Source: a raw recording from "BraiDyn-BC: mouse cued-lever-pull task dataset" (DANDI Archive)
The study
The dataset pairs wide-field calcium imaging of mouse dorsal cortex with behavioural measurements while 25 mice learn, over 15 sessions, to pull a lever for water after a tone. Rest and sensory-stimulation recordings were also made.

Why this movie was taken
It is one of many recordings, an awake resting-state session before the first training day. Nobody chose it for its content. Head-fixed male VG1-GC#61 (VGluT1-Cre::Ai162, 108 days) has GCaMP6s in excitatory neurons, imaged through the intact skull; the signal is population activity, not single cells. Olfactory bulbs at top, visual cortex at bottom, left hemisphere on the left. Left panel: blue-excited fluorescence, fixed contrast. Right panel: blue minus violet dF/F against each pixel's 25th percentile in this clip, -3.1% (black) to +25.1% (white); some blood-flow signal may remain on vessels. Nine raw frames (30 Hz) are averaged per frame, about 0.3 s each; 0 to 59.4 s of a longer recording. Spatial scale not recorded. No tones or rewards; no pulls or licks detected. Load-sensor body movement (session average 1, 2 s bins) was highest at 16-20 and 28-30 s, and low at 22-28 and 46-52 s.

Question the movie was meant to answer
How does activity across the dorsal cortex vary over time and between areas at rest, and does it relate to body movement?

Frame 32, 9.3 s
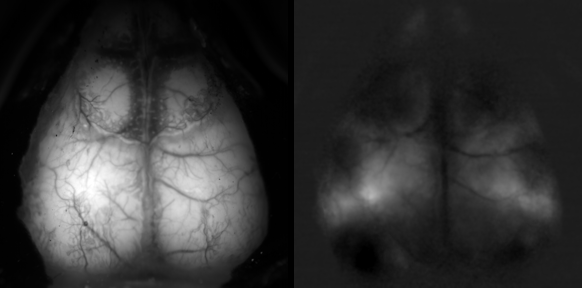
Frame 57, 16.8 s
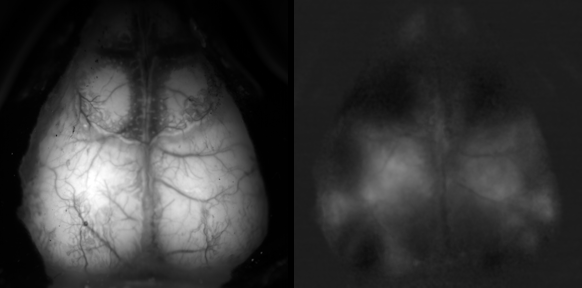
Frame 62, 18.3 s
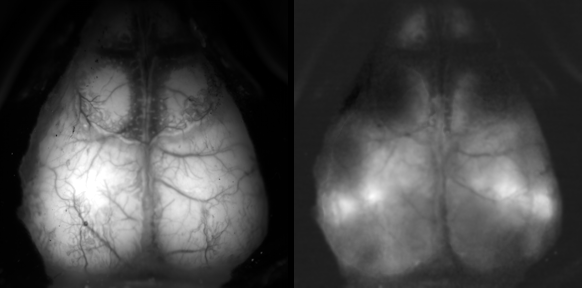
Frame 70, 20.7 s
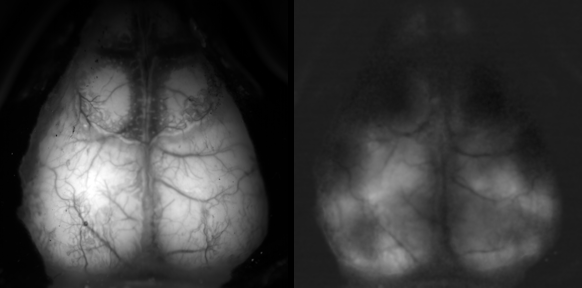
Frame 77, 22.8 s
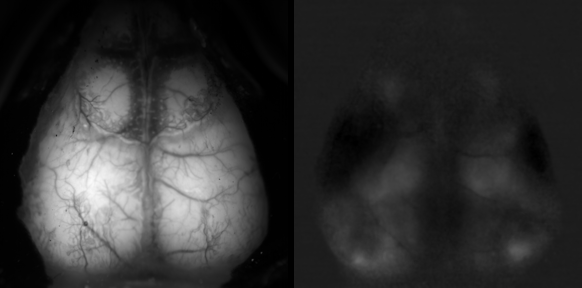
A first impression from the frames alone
Frontal cortex switches on in the quiet after each movement bout, about 2-5 s after the limb-trunk peak. Frames and notes: limb-trunk peaks near 7.8, 18.9, 36.3 (end of the long 29-36 s episode) and 44.7 s are followed by frontal peaks near 12.6, 23.1, 38.7-39.0 and 48.6 s, each about 1-3 s after the movement bins drop. The notes treat frontal activity as simply unrelated or slightly opposed to movement at zero lag. A lagged relation would look like that weak negative correlation. Inference: this could be a post-movement rebound in motor networks, an arousal rebound, or re-engagement of facial behaviour when the body stops. A delayed haemodynamic swing after movement is the main rival, although the 23.1 s onset within one frame is too fast for that alone. Only four cycles are seen.

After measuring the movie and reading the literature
Front of mouse cortex flares during still spells
In one minute of one resting mouse, patches at the front of both brain hemispheres lit up mostly while the animal was still (6 of 8 events), but none of five other clips showed this quiet-time preference or a reliable rise after movement, and published work already describes strong frontal activity at rest and after spontaneous stopping.

Tests that the lag claim needs but that could not be run: whole-session, full-rate load-sensor averages and face video. Tests that were run and went against it come next. Frontal signal has no positive lagged correlation with movement (r=-0.36 at zero lag, at most +0.03 later). Aligned to limb-trunk offset the rise is not significant (p=0.12). Within quiet runs the timing does not differ from uniform (p=0.22). No other clip repeats it: 0 of 4 with usable load offsets (p 0.16-0.98), and the quiet preference appears in 1 of 6 clips.

What is seen, in this one minute of one mouse: limb-trunk cortex follows body movement (r=0.84 at 0.9 s lag), and frontal events fall mostly in stillness (6 of 9, shift p=0.05; 5 of 6 quiet runs have one). Frontal mean is 2.8% in quiet and 0.8% in movement, and SD is 2.5 times larger in quiet, at all thresholds from 0.3 to 1.0. After load falls the frontal signal rises 2.4% (p=0.005), whichever run is dropped. The four events are not one type: 12.6, 38.7 and 48.6 s share a map (r 0.74-0.76), while 23.1 s is frontal plus visual.

Could processing have produced it? Blood-flow subtraction is unlikely: raw blue has the same peaks and the implied violet is flat there, except -1.8% at 48.6 s. The 25th-percentile baseline shifts levels, not timing. Nine-frame averaging blurs timing to 0.3 s and the load bins to 2 s, so a lock finer than 2 s cannot be tested against movement. The one-minute excerpt, with bouts alternating every few seconds, can itself make resting events appear to follow bouts; only six quiet runs are present. No projection is involved, but this is surface-weighted population signal.

Best explanation, about 55% and for this clip: intermittent bilateral anterolateral frontal activity at rest, damped during body-movement bouts. Frontal SD is lower in sustained limb-trunk bouts in 5 of 6 clips, but that is post hoc and untested. Against it, the five other clips show frontal activity as strong or stronger in movement. Cause and mechanism are untested, and unseen facial movement (about 20%) remains open.

Nearest known: PMC10592480 describes strong resting anterior lateral frontal fluctuations that fall in locomotion and return after it, with random phase. PMC10120783 reports raised anterior M2 in the 3 s after spontaneous stopping. I found no such analysis in the source passages read. Nothing is left as an established new result: the events are real, ordinary in kind, and over-read as a timed rebound.

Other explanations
(1) True offset-locked frontal stop or rebound response, about 10%. For: load-offset p=0.005; PMC10120783 reports raised anterior M2 in the 3 s after spontaneous stopping. Against: limb-trunk-offset p=0.12, no excess early in quiet, one of six quiet runs without an event, 0 of 4 other clips.
(2) Orofacial, whisking or eye movements made while the body is still, unseen by load and lick sensors, about 20%. For: a lateral band towards orofacial cortex at 12.6 and 48.6 s (2 of 4 events); frontal co-activity with movement in task clips. Against: no licks detected. Untested: no face video here. It could also be the content of the 'resting' events.
(3) Chance alignment or excerpt selection, about 13%. For: six quiet runs, thresholds and regions set after viewing, 1 of 6 clips, several statistics tried. Against: shift p 0-0.035 over thresholds, drop-one stability.
(4) Delayed haemodynamic swing, about 2%. Against: sub-second rise at 23.1 s, same waveform in raw blue, implied violet flat at the peaks. The -1.8% violet dip inflates the 48.6 s event (8.6% in blue alone).

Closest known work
Nearest: PMC10592480 (opened in passages), wide-field jRGECO1a in awake mice. Same: bilateral anterior lateral frontal cortex fluctuates strongly at rest, its variance falls in locomotion and increases again after offset; single-trial traces (Fig. 5A per text). Differs: random phase, not visible in offset-triggered averages; locomotion, not load-cell movement.
PMC10120783 (opened in passages), GCaMP6f, 7 mice. Same: anterior M2 activation raised in the 3 s after spontaneous locomotion stops; read as a stop signal. Differs: disk walking, increase already during stopping.
PMC12095750 (opened in passages): M1 corticothalamic neurons suppressed during movement; similar sign, one cell type.
PMC12307678 (source, opened in passages): no report found.
Left as new: nothing established; only an untested offset lock for small non-locomotor movements.

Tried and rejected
Missing and not possible here: whole-session and full-rate load-sensor averages, face/eye video, measured violet channel, regression correction, a second rest clip of this mouse.
Came out against: lagged correlation with movement, frontal r=-0.36 at zero lag and at most +0.03 at 3-7 s later (blue only -0.21 at zero, no positive peak); frontal v limb-trunk +0.17 with frontal 4.2 s later but +0.45 with frontal 6 s earlier, so direction is not shown; limb-trunk-offset alignment p=0.12; timing within quiet p=0.22; other clips 0 of 5, with quiet-minus-moving frontal mean negative in 5 of 5 at threshold 0.4 (-1.0, -1.7, -0.2, -3.6, -4.9) and SD ratio 0.39-0.95; frontal and limb-trunk positively correlated in 5 of 5 (0.27-0.72).
Rejected: haemodynamic waveform as sole cause. A first script failed after the main movie and was corrected. Regions were placed by eye from mean and SD maps; p values are uncorrected for several statistics.

